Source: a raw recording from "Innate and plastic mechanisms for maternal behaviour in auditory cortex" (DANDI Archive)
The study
Mouse pups away from the nest emit ultrasonic distress calls, and virgin females can learn to retrieve them while co-housed with a mother and litter. The authors imaged calcium in excitatory or inhibitory neurons of the auditory cortex of female mice during pure tones, recorded pup calls and calls morphed in tempo, to ask how much call sensitivity is innate and how experience and oxytocin shape it.

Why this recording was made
It is one of many, collected to compare sound responses before and after co-housing. This virgin C57BL/6 female was co-housed during playback of slowed calls and imaged after she had begun to retrieve pups; the file is labelled 'postretrieval_r2'. Calls with changed inter-syllable intervals were played; sound times are not stored, so brightening cannot be tied to a given call. In vivo two-photon imaging, one grey panel: a calcium indicator (type not recorded) in excitatory neurons; a cell brightens as calcium rises with firing. 232 frames, about 0.26 s apart, 0 to 59.14 s, from raw frames 21-254 of 1620. Three-frame running mean (0.8 s), light smoothing, fixed contrast, gamma 0.7, enlarged 1.5-fold; no motion or bleaching correction. Scale not recorded; the view may be rotated or mirrored.

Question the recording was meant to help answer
Which excitatory neurons, if any, change in brightness while morphed calls are played, and how do responses depend on call tempo and experience?

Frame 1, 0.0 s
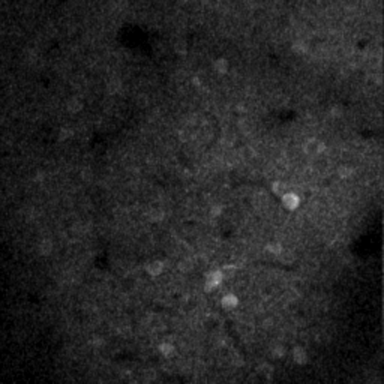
Excitatory neurons of the auditory cortex receive sound-driven input from the thalamus and from one another. When one fires, voltage-gated channels admit calcium, the indicator binds it, and the soma brightens, then fades over roughly a second as calcium is pumped out, so the signal is a slow trace of spiking. In other work, co-housing with a mother and litter, together with oxytocin, reshapes how these cells respond to pup calls. This recording asks which cells in a female that now retrieves pups respond when the gaps between syllables are changed.

At the outset most of the labelled population looks quiet: many somata barely rise above the diffuse neuropil, a mesh of dendrites and axons, and some show as faint rings because the indicator is largely kept out of the nucleus. Three somata stand out, two of them close neighbours and one farther off. Two of these look filled rather than ringed, so their brightness may reflect heavy expression or indicator in the nucleus as much as recent firing; one frame cannot separate these. Short bright segments nearby are probably dendrites. The dark patches and bands are probably blood vessels, which contain no indicator and shadow the tissue beneath. Only changes from this baseline will reveal activity.

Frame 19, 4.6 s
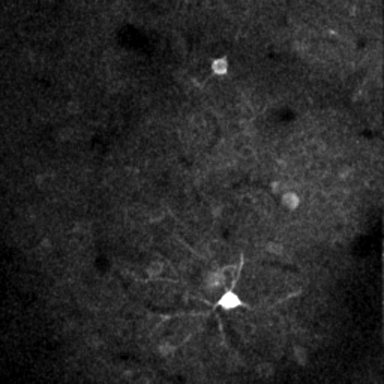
Between 3.8 and 4.6 s two excitatory neurons, far apart, went from near baseline to bright, probably each firing a burst. The lower cell of the neighbouring pair responds most: its soma saturates the display, hiding the true peak, and dendrites radiating from it become visible. Spikes probably travelled back into these dendrites and opened calcium channels there, though synaptic input could add calcium too. The second cell lights as a ring with a short process beside it, its nucleus still dimmer. The upper cell of the pair joins weakly, its soma rising and its curved dendrite appearing just after the lower cell's rise. Most other somata stay quiet, so activity is sparse. A shared sound could have driven these cells, but so could spontaneous firing.

Before this, the upper cell had faded over about 3 s, suggesting that calcium was falling from earlier firing. A small spot, perhaps a dendrite in cross-section, and a short process some way from it also brightened and faded. The isolated bright soma barely changes, which favours strong expression there; the lower cell of the pair, however, is clearly responsive.

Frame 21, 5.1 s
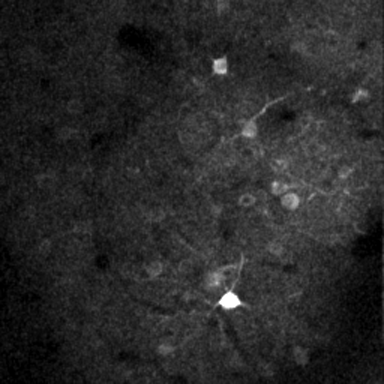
A second set of excitatory neurons has probably become active as calcium from the first burst clears, and the surrounding neuropil rises with them. Over 0.5 s, a soma beside a smaller vessel emerges with a long, probably apical, dendrite. The small cell touching the isolated bright soma brightens, a nearby cell appears as a ring around a dark nucleus, and thin processes light up around them. The diffuse signal of unresolved dendrites and axons rises by about 5% across the field, most in the part that holds these cells. That fits a widely shared input better than excitation confined to a few neighbours, but does not identify it.

The strongly responding cell of the pair remains saturated while most of its dendrites fade. Thin dendrites have much membrane for their volume, so pumps can clear calcium there faster than from the soma. The process beside the other early responder fades too, and its soma looks less ringed.

However, a small depth shift could also hide some processes and reveal others; the isolated soma's altered internal texture supports that caution. Whether the new cells fade like transients will help decide.

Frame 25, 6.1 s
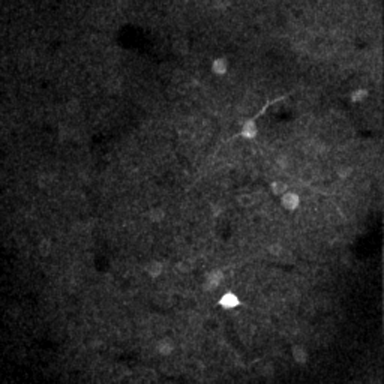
Calcium is probably clearing from most of the second set of excitatory neurons, while the cell beside the vessel stays raised. The ringed neuron weakens by 5.6 s and is barely distinguishable at 6.1 s, the small cell touching the isolated soma dims more modestly, and the thin processes around them sink into the neuropil. A decline over about a second fits extrusion after brief firing.

The vessel-side neuron keeps a bright soma and proximal apical dendrite, so it may still be spiking or clearing calcium slowly. Its distal apical spots disappear while finer basal branches become clearer, a swap that global clearance would not readily produce; a small depth shift therefore probably contributes, and some of the fading may not be calcium.

Among the first responders, the distant cell dims, now lacking its angular outline, whereas the lower cell of the pair remains saturated after its upward dendrite faded by about 5.6 s. Saturation could conceal a substantial fall in its somatic calcium.

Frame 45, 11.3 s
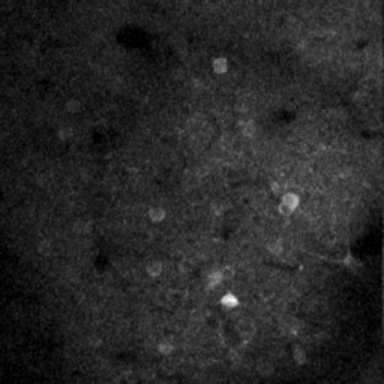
Activity is passing from one small group of excitatory neurons to another. The vessel-side cell holds its soma and proximal dendrite bright until about 7.9 s, then sinks almost into the neuropil by 9.5-10.5 s while its neighbours stay visible. This favours a genuine, prolonged calcium transient, though depth shift may still affect its fine branches. The lower cell of the pair leaves saturation and declines over seconds, probably clearing a large calcium load.

By 7.9 s the upper pair cell brightens and its long dendrites emerge, most fading by 9.5 s. At the same time, a distant cell flashes as a ring with a process, almost gone within a second, and a dendritic spot becomes bright, peaking near 8.7 s. Another soma rises at 10.5 s; by 11.3 s a ringed cell appears against the isolated soma, and branching processes light beside the large vessel. Near-synchrony at 7.9 s could reflect a call or spontaneous network activity.

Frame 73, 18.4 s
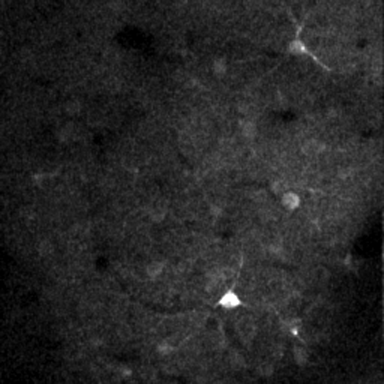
A quieter spell is interrupted by the cell beside the smaller vessel, then ends in activity shared by separated excitatory neurons. Calcium is mostly clearing at first: the ringed cell against the isolated soma and the branches beside the large vessel are largely gone by 12.5 s, and the lower cell of the pair declines to its dimmest since its first burst. Brief signals still appear, including a small ringed neuron that peaks near 12.3 s and a short dendritic segment at 14.8 s. At about 15 s the cell beside the smaller vessel regains its soma and dendrite for about 2 s while the neuropil across the field rises by about 5%. Both did much the same near 5 s, so a broad input probably reached this cortex again.

Between 17.2 and 18.4 s the lower pair cell saturates again and its apical and basal dendrites reappear, strengthening the case for spike bursts that invade the dendrites. A distant neuron emerges with several dendrites, and the dendritic spot brightens along a thin process. That spot was also bright at 12.5-13.6 s without a burst in the pair cell, so it probably belongs to another neuron or received local input. A call or spontaneous network activity could explain this coincidence.

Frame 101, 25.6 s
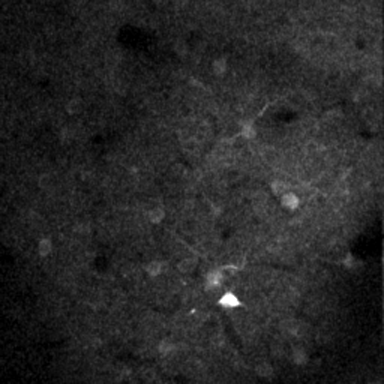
The excitatory neurons clear one round of activity and then begin another, with a partly different membership. After 18.4 s the distant cell loses its dendritic signal within about 1.3 s, while its soma fades until it is nearly lost by 23.3 s; the dendritic spot also sinks. The lower pair cell drops out of saturation over about 5 s, consistent with slow calcium clearance from a large soma.

Between 23.3 and 24.3 s it saturates again and its apical dendrite briefly returns, so it has probably fired another burst. A soma beside the large vessel lights with it, and the upper pair cell follows about half a second later with a bright soma and long dendrites. The distant cell stays quiet, so the lower pair cell's bursts do not always recruit the same partners.

By 25.6 s the cell beside the smaller vessel shows two dendrites and the neuropil begins to rise. This is the cell that lit near 5 and 15 s. A spacing of about 10 s is what a regularly repeated input, such as playback, would produce, although the sound times are not stored. The lower pair cell's bursts, near 4, 18 and 24 s, show no such spacing.

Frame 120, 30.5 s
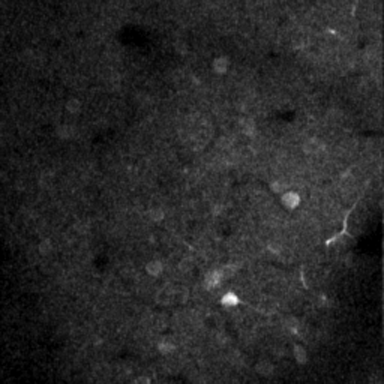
The excitatory neurons mostly clear calcium from the last round, a small group fires briefly, and then dendrites of a different group light up. The upper pair cell loses most of its curved dendrite by 26.4 s while its soma dims more slowly. The cell beside the smaller vessel stays bright past 26.4 s, then sinks toward the neuropil by 29.7 s; the neuropil rise that came with it peaks near 26 s and is gone by 27.4 s.

Around 28 s three separate signals rise nearly together. The saturated part of the lower pair cell's soma, which had been shrinking, regrows by about half, probably from a small further burst. The dendritic spot seen in earlier rounds brightens with its thin process, peaking near 28.7 s. The far-off ringed cell brightens about threefold over background and fades within about a second, a genuine transient rather than a focus change because the isolated soma holds steady.

Between 29.7 and 30.5 s a forked dendrite beside the large vessel brightens sharply, along with a separate segment and distant spots. No parent soma is visible, so these probably belong to cells outside the plane, activated by spikes or local input.

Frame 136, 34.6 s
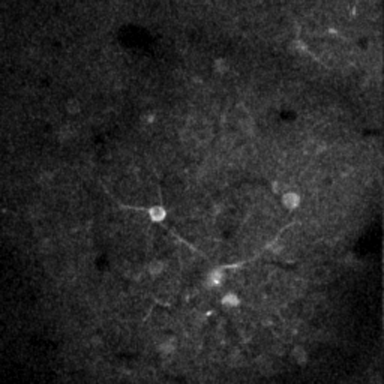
The excitatory neurons pass through a quiet spell, then a new group fires almost together. The forked dendrite and separate segment from the last round have nearly vanished by 31.7-32.5 s, fitting rapid calcium clearance from thin processes. The lower pair cell, with its larger somatic load, keeps declining over seconds. During the lull the dendritic spot peaks around 31.2-31.7 s, and another, far away and first seen near 2 s, lights near 33.8 s. By then the neuropil across the field has risen by about 7%, before any strong somatic burst, so many unresolved processes are already active. The tissue starts to shift slightly at the same time, so focus or growing arousal may contribute.

Between 33.8 and 34.6 s the faint neuron that rose modestly near 10.5 s becomes a bright ring with several dendrites, probably from a spike burst spreading into them; its nucleus stays dark. The upper pair cell regains its long curved dendrite, a compact spot beside the pair flashes, and distant processes light too. The lower pair cell does not join in, so even close neighbours can be recruited separately. A call or spontaneous network activity could explain the near-synchrony; the averaging hides who led.

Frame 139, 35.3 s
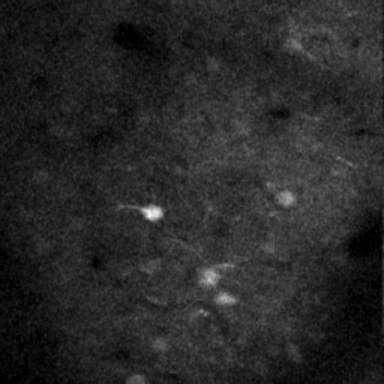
The ringed neuron that fired in the last round still carries a high calcium load, but the brain itself is probably moving, so much of this change is not clearance. Its soma stays bright while the dark nucleus disappears between 34.8 and 35.3 s. By then the tissue has slid sideways by about a third of a soma, and averaging across that slide smears the ring. The focal plane has probably also moved onto cytoplasm above or below, since vessel outlines soften and a soma appears at the edge of the field.

The ringed cell therefore keeps one dendrite but loses others, and the upper pair cell loses its distal curved dendrite by 35.1 s while the proximal part stays. Calcium clearance from thin processes may add to this fading, but cannot be separated from it. Likewise, a short segment near the large vessel need not be newly active. The animal may have moved, and in other work movement itself changes auditory cortical firing, with activity on average suppressed during locomotion (PMC10499203).

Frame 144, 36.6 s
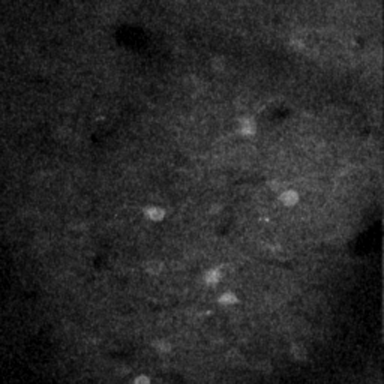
The ringed neuron is now probably clearing the calcium from its recent burst, while the cell beside the smaller vessel becomes active again. The ringed cell's soma loses roughly half its signal from 35.3 to 36.6 s, and its remaining dendrite is almost gone by 36.1 s. The isolated bright soma falls far less, so focus alone is unlikely to explain the drop. The nucleus does not reappear as a dark centre.

The cell beside the smaller vessel rises from a faint smudge at 35.3 s to a clear soma with a dendrite skirting the vessel by 35.8-36.1 s, then softens. Refocusing may help, because the isolated soma sharpens as it appears. However, this is about 10 s after its last rise, as its two previous intervals were, which favours a spike burst driven by a regularly repeated input. The upper pair cell loses most of its remaining dendrite.

The tissue, displaced by nearly half a soma, jumps most of the way back after 36.1 s. Averaging across that jump doubles one bright spot and other fine detail, so the second spot need not be a newly active process, and the faintest part of the ringed cell's decline may be smear.

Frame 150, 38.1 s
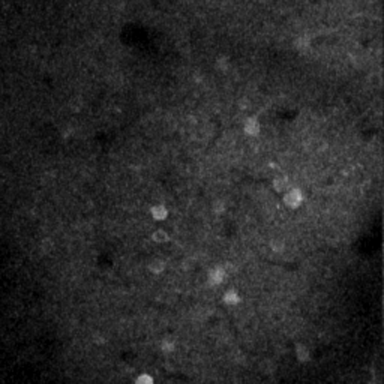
A neuron at the edge of the field gives the strongest new signal while calcium keeps clearing from the cell beside the smaller vessel. The edge soma brightens markedly by about 37.1 s and stays bright to 38.1 s, after the sideways jump is over; it has probably fired, although the shifted tissue also brings more of it into view. The neuropil across the field climbs to its highest level so far, about 8% above its usual level, so activity in unresolved processes is probably raised widely. Movement and focus may add to this.

The cell beside the smaller vessel keeps its dendrite until about 37.1 s, then loses it while its soma dims but stays distinguishable, as expected if thin processes clear faster. A small neuron beside the previously active ringed cell, not visible at 37.6 s, appears by 37.9 s as a thin ring around a dark nucleus and gains a faint process by 38.1 s. It may have fired briefly. However, the small cell touching the isolated soma also becomes ringed and the isolated soma's texture changes, so the plane has probably moved through more nuclei. The neighbouring pair shows no new burst.

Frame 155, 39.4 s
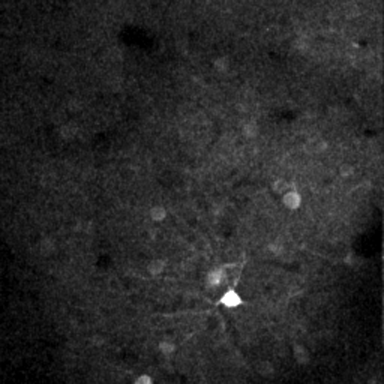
The neighbouring pair of excitatory neurons becomes active again, this time in sequence. The upper cell leads: by 38.7-38.9 s its soma brightens modestly and its curved dendrite returns. The lower cell is only starting to rise at 38.9 s, then climbs steeply to saturation by 39.4 s as its apical and long basal dendrites appear, again fitting a spike burst that invades the dendrites. Averaging would spread the stronger signal earlier, so the upper cell's lead is probably real. The upper cell could have helped excite the lower, but a shared input reaching them at different delays, such as successive syllables, would also fit.

Elsewhere calcium is probably clearing. The vessel-side cell sinks almost into the neuropil, the previously active ringed cell keeps dimming, and the small ringed neuron is nearly gone by 39.2 s, its thin process briefly outlasting the ring. The isolated soma becomes smoother and rounder, so a depth shift probably contributes to these losses, but it hardly explains the lower cell's surge.

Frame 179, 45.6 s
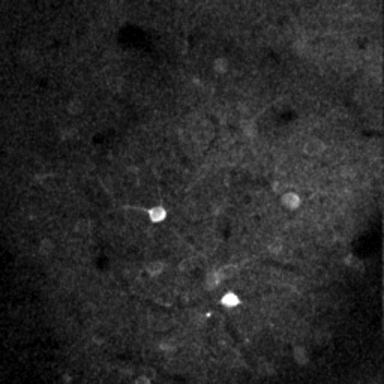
The excitatory neurons clear the pair's activity while small groups elsewhere take turns, until a neuron that had been fading fires strongly. The lower pair cell loses its long basal dendrites by 40.5 s and its apical dendrite by 41.5 s, while its soma stays saturated. The soma's visible extent shrinks by 42.5 s, then grows again at 43.5 s as the proximal apical dendrite returns, so a smaller second burst is likely. The small ringed neuron that lit near 12.3 s brightens at the same moment and almost disappears by 44.5 s. The edge soma clears over several seconds.

Two distant neurons with short processes brighten by about 40.5-41 s and fade over 2-4 s. They sit far apart but also lit together near 18.5-19 s, which hints at shared input. Between 44.5 and 45.6 s the ringed neuron that fired at 34.6 s becomes bright again with dendrites, too strong a rise for refocusing alone, while the neuropil starts to climb. The upper pair cell's curved dendrite returns faintly, and the compact spot beside the pair brightens. Both also lit with the ringed neuron at 34.6 s, so this group may share an input. Shared sound or spontaneous activity remains possible.

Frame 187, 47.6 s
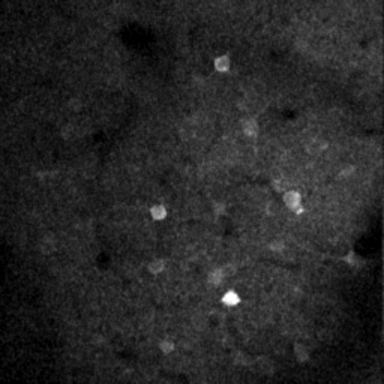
Calcium signals pass from the ringed neuron to several other excitatory neurons as a field-wide neuropil rise peaks. The ringed neuron falls by roughly a quarter between 45.8 and 46.3 s and loses its dendrite, then holds fairly steady. Its nucleus was already nearly as bright as its rim at 45.6 s, so the change fits clearance from a burst, with any depth shift adding little.

The cell beside the smaller vessel brightens by 46.3 s with its vessel-skirting dendrite, which weakens by 46.9 s while the soma persists. The neuropil peaks with it at about 46.1 s, about 7% above its usual level. This is again about 10 s after the cell's last rise, its fifth at that spacing, so an input on a fixed schedule is increasingly likely. Curved processes flank the isolated soma at 46.3 s; one fades by 47.4 s as a compact spot brightens on the other side. Local dendritic calcium or newly exposed processes could explain these.

The clearest new somatic event is the distant cell that fired with the lower pair cell at 4.6 s: it turns from a faint smudge at 46.9 s into a bright ring by 47.4 s and shows a thin process by 47.6 s. It fires this time while the lower pair cell, still saturated, shows no dendritic reactivation.

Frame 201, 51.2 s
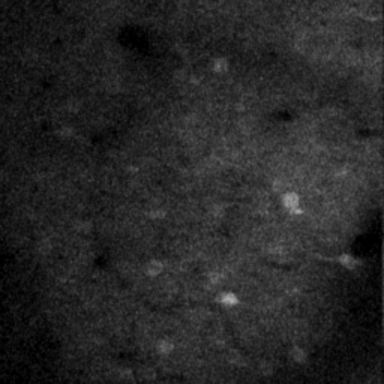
The excitatory neurons enter a lull, clearing calcium with no strong new somatic burst. The cell beside the smaller vessel goes first, sinking into the neuropil by 48.9 s. The ringed neuron drops quickly to 48.9 s and is nearly lost by 51.2 s, while the distant neuron loses its thin process early and its soma fades over about 3 s. The isolated soma stays fairly steady to 50.7 s, so most of this is probably real clearance. The lower pair cell finally leaves saturation; its dip at 48.9 s and partial recovery, without dendrites lighting up, look more like a focus change than firing.

By 51.2 s the tissue has probably moved again: somata and vessel edges smear sideways, and even the isolated soma dims, so the last step down overstates clearance. The soma beside the large vessel stays visible, and its side process is clearer, while a thin curved process appears far off from about 50.7 s. Either could be weak dendritic calcium or refocusing.

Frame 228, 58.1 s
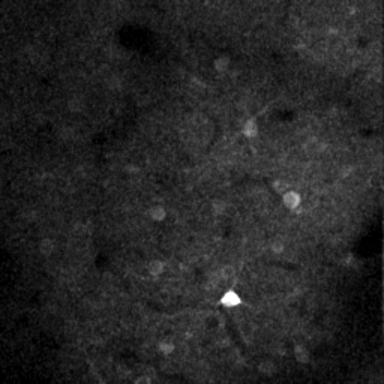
The lull ends with excitatory neurons firing one after another rather than as one group. By 52.2 s the ringed neuron, which had been barely visible, becomes bright with a thin process, fades by 54.8 s, then rises again with its process by 55.8 s. These are probably two brief spike bursts, because the isolated soma holds fairly steady, having recovered as the tissue settled. Near 53 s the dendritic spot that lit near 2 and 34 s flashes again, and the lower pair cell brightens slightly as the tissue settles, without visible dendrites.

Next, the cell beside the smaller vessel emerges between 55.8 and 56.8 s with its dendrite and finer branches as the neuropil rises by about 4%; by 58.1 s the dendrite is fading faster than the soma, as in its earlier transients. It again returns about 10 s after its last rise, its sixth in the recording.

The lower pair cell dims to its lowest near 57 s, then saturates by 58.1 s as its apical and basal dendrites reappear, fitting another burst that invades them. It does so well after the other cell, when the neuropil is already falling, so the two need not answer the same input. The isolated soma looks rounder and the soma beside the large vessel dims, so some depth shift is likely, but it hardly explains this surge.

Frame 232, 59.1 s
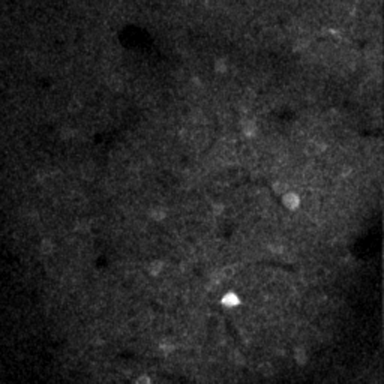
The excitatory neurons are now clearing calcium from the last staggered firing, again fastest in their thin processes. The lower pair cell loses its long apical and basal dendrites by about 58.6 s, leaving short stubs, while its soma stays near saturation and shrinks in visible extent by 59.1 s. The vessel-side cell's dendrite is gone by 58.9 s and its soma sinks toward the neuropil. Meanwhile a distant spot brightens from 58.4 s into a short, thin process by 58.9 s, with no clear parent soma, so it is probably a dendrite activated by spikes or local input.

Some of this is probably depth shift: the isolated soma loses its rim, several quiet somata dim together, and a thin vessel is exposed over more of its length.

Across the minute, activity is sparse and its membership changes. The lower pair cell returns most strongly but at irregular times. The cell beside the smaller vessel is weaker but returns about every 10 s, so it is the likelier follower of a scheduled sound. Without sound times, its tuning to call tempo, or any effect of experience, remains open.

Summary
Excitatory neurons of the auditory cortex combine thalamic and local input. When they spike, calcium enters, the indicator brightens, and the signal fades as calcium is cleared. Here activity was sparse: small, changing groups fired while most somata stayed near the neuropil level. The lower cell of the neighbouring pair responded most, saturating near 4.6, 18.4, 24.3, 39.4 and 58.1 s, with probable smaller bursts near 28 and 43.5 s. Its dendrites lit up with the strong bursts, probably as spikes invaded them, and faded before the soma. A ringed neuron fired at 34.6, 45.6, 52.2 and 55.8 s, after a modest rise at 10.5 s. The cell beside the smaller vessel was weaker but regular, rising near 5, 15, 25.5, 35.7, 45.7 and 56 s. The neuropil across the field rose by about 4–7% with most of these, showing wider activity that single somata miss. Brain movement, clearest near 35–36 and 51 s, changed focus, so many weak brightenings and fadings remain uncertain.

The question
The movie answers this partly. It shows which neurons change: clearly the lower pair cell, the ringed neuron, the upper pair cell (4.9, 7.9, 25.3, 34.6, 39.2 s), a distant cell (4.6 and 47.4 s) and the cell beside the smaller vessel. The isolated bright soma changes little. The best candidate for a sound response is the cell beside the smaller vessel. It rises about every 10.2 s, and in two other recordings of the same field it keeps the same 40-frame schedule, counted from the start of each recording, in all 17 repeats. Spontaneous firing would hardly do that, so playback or something else delivered with each trial probably drives it. Sound times are missing, so no rise can be assigned to a given call, and nothing is shown about tempo preference. The lower pair cell does not follow this schedule, so its bursts may be spontaneous or depend on particular calls. One of the other recordings was made before co-housing, so this cell's timing did not need that experience; focus and contrast differ too much to compare response sizes.

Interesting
1. The regular cell varies from repeat to repeat: it stays bright for over 3 s from 5 s, but about 2 s from 15 s. Different call tempos could prolong or shorten its firing, but so could background activity or focus, and it also rises weakly off schedule near 19 and 42 s. Confidence is high for the schedule, low for tempo. Sorting repeats by the call played would test it.

2. Close neighbours fire separately. The upper pair cell fired without the lower at 34.6 s and led it near 39 s, but followed it by about half a second near 4 and 24 s. A fixed chain from one to the other would not reverse; shared inputs of varying delay would fit. Confidence is moderate, because averaging blurs timing. Faster imaging with known sound times, or paired patch recording, would test this.

3. The isolated soma stays bright and looks filled while others flicker. Indicator may have entered its nucleus through heavy expression; in other work, neurons whose nuclei fill with a GCaMP indicator respond less (PMC9699699). Confidence is moderate for heavy expression, low for altered function. A depth stack, a nuclear marker and targeted electrical recording would test it.

